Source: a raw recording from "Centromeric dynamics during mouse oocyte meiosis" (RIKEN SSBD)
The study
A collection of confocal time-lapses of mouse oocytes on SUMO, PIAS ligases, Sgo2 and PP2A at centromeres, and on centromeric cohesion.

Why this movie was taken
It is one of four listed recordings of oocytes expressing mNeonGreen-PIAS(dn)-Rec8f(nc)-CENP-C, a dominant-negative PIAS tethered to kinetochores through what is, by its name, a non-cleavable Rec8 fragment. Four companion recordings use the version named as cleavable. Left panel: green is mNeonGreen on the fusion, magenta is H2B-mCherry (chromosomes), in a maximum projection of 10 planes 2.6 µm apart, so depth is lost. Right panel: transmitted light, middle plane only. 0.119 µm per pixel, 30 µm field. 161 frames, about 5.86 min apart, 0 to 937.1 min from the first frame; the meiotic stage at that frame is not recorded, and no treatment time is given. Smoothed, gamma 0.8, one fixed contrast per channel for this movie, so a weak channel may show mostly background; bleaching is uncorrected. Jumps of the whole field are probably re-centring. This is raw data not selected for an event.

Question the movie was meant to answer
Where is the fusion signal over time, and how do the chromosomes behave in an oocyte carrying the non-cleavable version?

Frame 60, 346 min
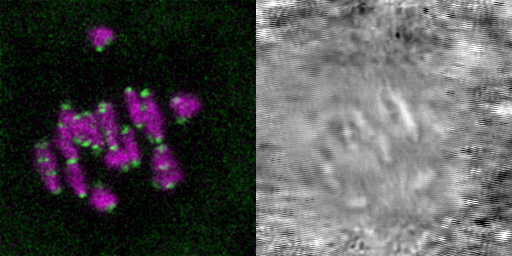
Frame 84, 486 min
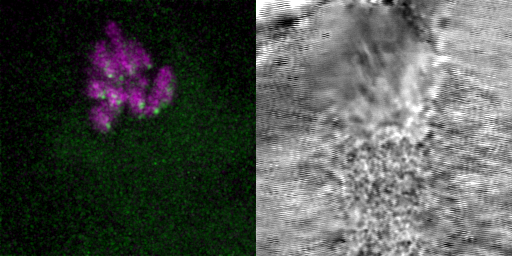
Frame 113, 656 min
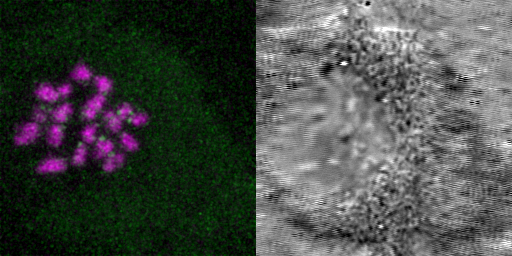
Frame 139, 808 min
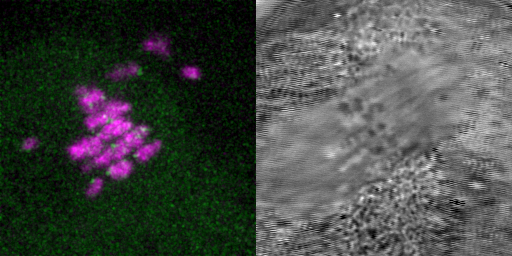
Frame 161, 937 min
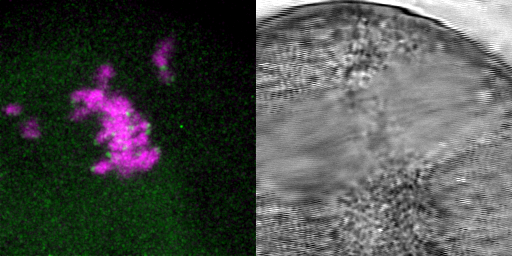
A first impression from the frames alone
Off-plate bodies become more numerous and two-sided during the metaphase II-like hold, suggesting progressive cohesion loss as well as faulty attachment. Seen: one clear stray at 668 and 720 min, about four at 750, about five at 773, and several in most sampled frames from 826 to 908, by then on both sides of the plate. Four or so bodies remain off the plate at 937 min. Many are small and compact compared with plate rods. Known: sisters held under spindle tension for hours can separate gradually without anaphase (cohesion fatigue), which would scatter single chromatids toward both poles. Inference: some strays may be sisters released one pair at a time, a failure that builds with time, whereas a simple attachment fault should improve as the spindle matures. Persistent PIAS(dn) could weaken centromeric cohesion, but one oocyte cannot show this. The rise is not strictly monotonic, and the spindle turning side-on makes later strays easier to see.

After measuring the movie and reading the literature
Half-size chromosome bodies scatter in an arrested egg
In one mouse egg of one that could be followed, carrying a lasting block of the SUMO pathway at its centromeres, bodies with about half the DNA-label signal of a normal egg chromosome appear on both sides of the second-division plate; they are probably sisters that came apart too early, but when and why they parted was not tested.

The tests that would decide this cannot be run here: sister-centromere counts, 3D stacks, a side-on meiosis II control, a second non-cleavable egg, and removal of spindle tension. Unnormalised size, which could be run, did not separate late strays from early bodies (aperture signal p=0.14, half-maximum area p=0.60, early n=6). What follows concerns one egg.

A meiosis II egg should hold 20 dyads, each a pair of joined sisters, on one plate. In this egg, carrying dominant-negative PIAS on the fragment named non-cleavable, the field follows the egg's own set after anaphase I. Separate, mostly dyad-like bodies are seen at frames 109-119. Detached bodies then rise from 0.3 per frame (115-120) to 5.0-5.3 (142-161) at every threshold tried, and lie on both sides in each of the last ten frames. The first reader's observation stands.

Many strays carry little H2B. Normalised to a mean dyad, the median falls from 1.04 early to 0.51 late. Two or more bodies below 0.6 are present in 23 of 24 late frames and 0 of 13 frames 108-120; 0 of 30 measurements in the cleavable egg L36 are that small, although only 8 of those are later than frame 120. By length only chromosome 19 should give so small a dyad. Total H2B rises similarly in L36, so growth of label alone does not explain the change. Premature sister separation is the best explanation (inference, about 65%).

Progressive loss is weaker. Stray count follows plate orientation as well as time; in side-on frames from 132 on, rho is 0.34-0.40 (p 0.04-0.09), and the count is flat after about frame 140. Bodies rejoin the plate, so strays do not count separated pairs. Sisters loosened by telophase I and dispersed as the spindle matured would look the same. The projection can exaggerate the rise and the smallness, but cannot create detached bodies.

Replication is untestable: 0 of 3 other non-cleavable movies keep the egg's set in view. L45 never leaves meiosis I. Cause by PIAS(dn) is untested.

The likely source, Ding et al. 2018, could not be opened; PMC12436617 cites it as showing that SUMO and PIAS are needed for pericentromeric cohesion after anaphase I, so this is probably the intended result. The nearest paper opened, PMC9858517, already describes gradual separation, scatter and return of single chromatids in metaphase II eggs after partial Rec8 loss. What remains open is the timing under PIAS(dn). Centromere-stained spreads at early and late metaphase II would settle it.

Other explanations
1. Progressive tension-driven release through the hold (cohesion fatigue): 15-20%. For: count rises 0.3 to 5; the small bodies first appear at frame 121. Against: flat after about frame 140, weak side-on-only trend. Single chromatids need not leave the plate, so strays do not count separations.

2. Whole dyads misaligned by faulty attachment, no cohesion loss: 25%. For: some strays are 0.8-1.1 units; half-maximum area does not differ from early bodies. Against: two or more bodies below 0.6 in 23 of 24 late frames, none in L36.

3. Viewpoint: strays hidden along the axis while end-on. Probably explains part of the early rise (inference); it does not by itself explain small sizes.

4. Measurement bias in projected data: out-of-focus strays dim between planes 2.6 µm apart, and the brightening plate raises the cut-off, so strays read too small. Contributes; total H2B also rises in L36 without small bodies appearing, but only 8 L36 bodies are late.

5. Separase activity or injection/light damage unrelated to PIAS: 10%. Not excluded with one egg.

6. Polar body chromosomes taken for the egg's: under 5%.
Rivals 1, 3, 4 and 5 can be true together with premature separation, so the figures overlap.

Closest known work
Nearest opened: PMC9858517 (passages read). Partial Rec8 degradation in metaphase II mouse eggs gives gradual sister separation; most single chromatids stay near the equator and about 62% of misaligned ones return. Same: bodies leaving and rejoining the plate over hours. Differs: direct Rec8 depletion, 3D tracking. Left as new: at most the time course under tethered PIAS(dn), in one egg.

Ding et al. 2018 (no PMC id found, not opened; known through PMC12436617): by citation, same cohesion requirement for SUMO/PIAS after anaphase I; time course unknown.

PMC12618256 (passages read): tunable REC8 degradation gives up to four single chromatids at 1.5 h and a continued increase. Similar number; other cause.

PMC3149067 (passages read): scattering by uncoordinated partial cohesion loss in human cells held in mitotic metaphase. Same idea of fatigue; other cell and division.

PMC5454377 (passages read): premature sister separation in aged mouse eggs (63% versus 8% young). Fixed counts, securin cause.

PMC12436617 (passages read): cohesin protection not robust in metaphase II when separase inhibition is removed; many single sisters.

PMC8629431 (passages read): loss of centromeric Rec8 gives single chromatids after meiosis I. PMC7617652 (passages read): human SGO2 loss weakens cohesion.

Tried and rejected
Fusion foci per stray: too dim late. Total bodies by intensity peaks: not decisive, mostly 18-26 in the main movie because plate bodies overlap. Unnormalised size: aperture signal and half-maximum area did not separate late from early bodies. Replication in L16, L25, L14: egg set out of view. L45 as a meiosis II control: no anaphase I seen. L36 is a partial control: its plate is end-on, so axial strays could overlap it, though a rosette of about 20 bodies argues against many being separated.

Could the projection have made this? It hides axial strays early, dims out-of-focus strays late and merges plate bodies. Up to 301 saturated red pixels late understate the total and so overstate relative stray size. It cannot create detached two-sided bodies, but it can exaggerate the rise and the small sizes.

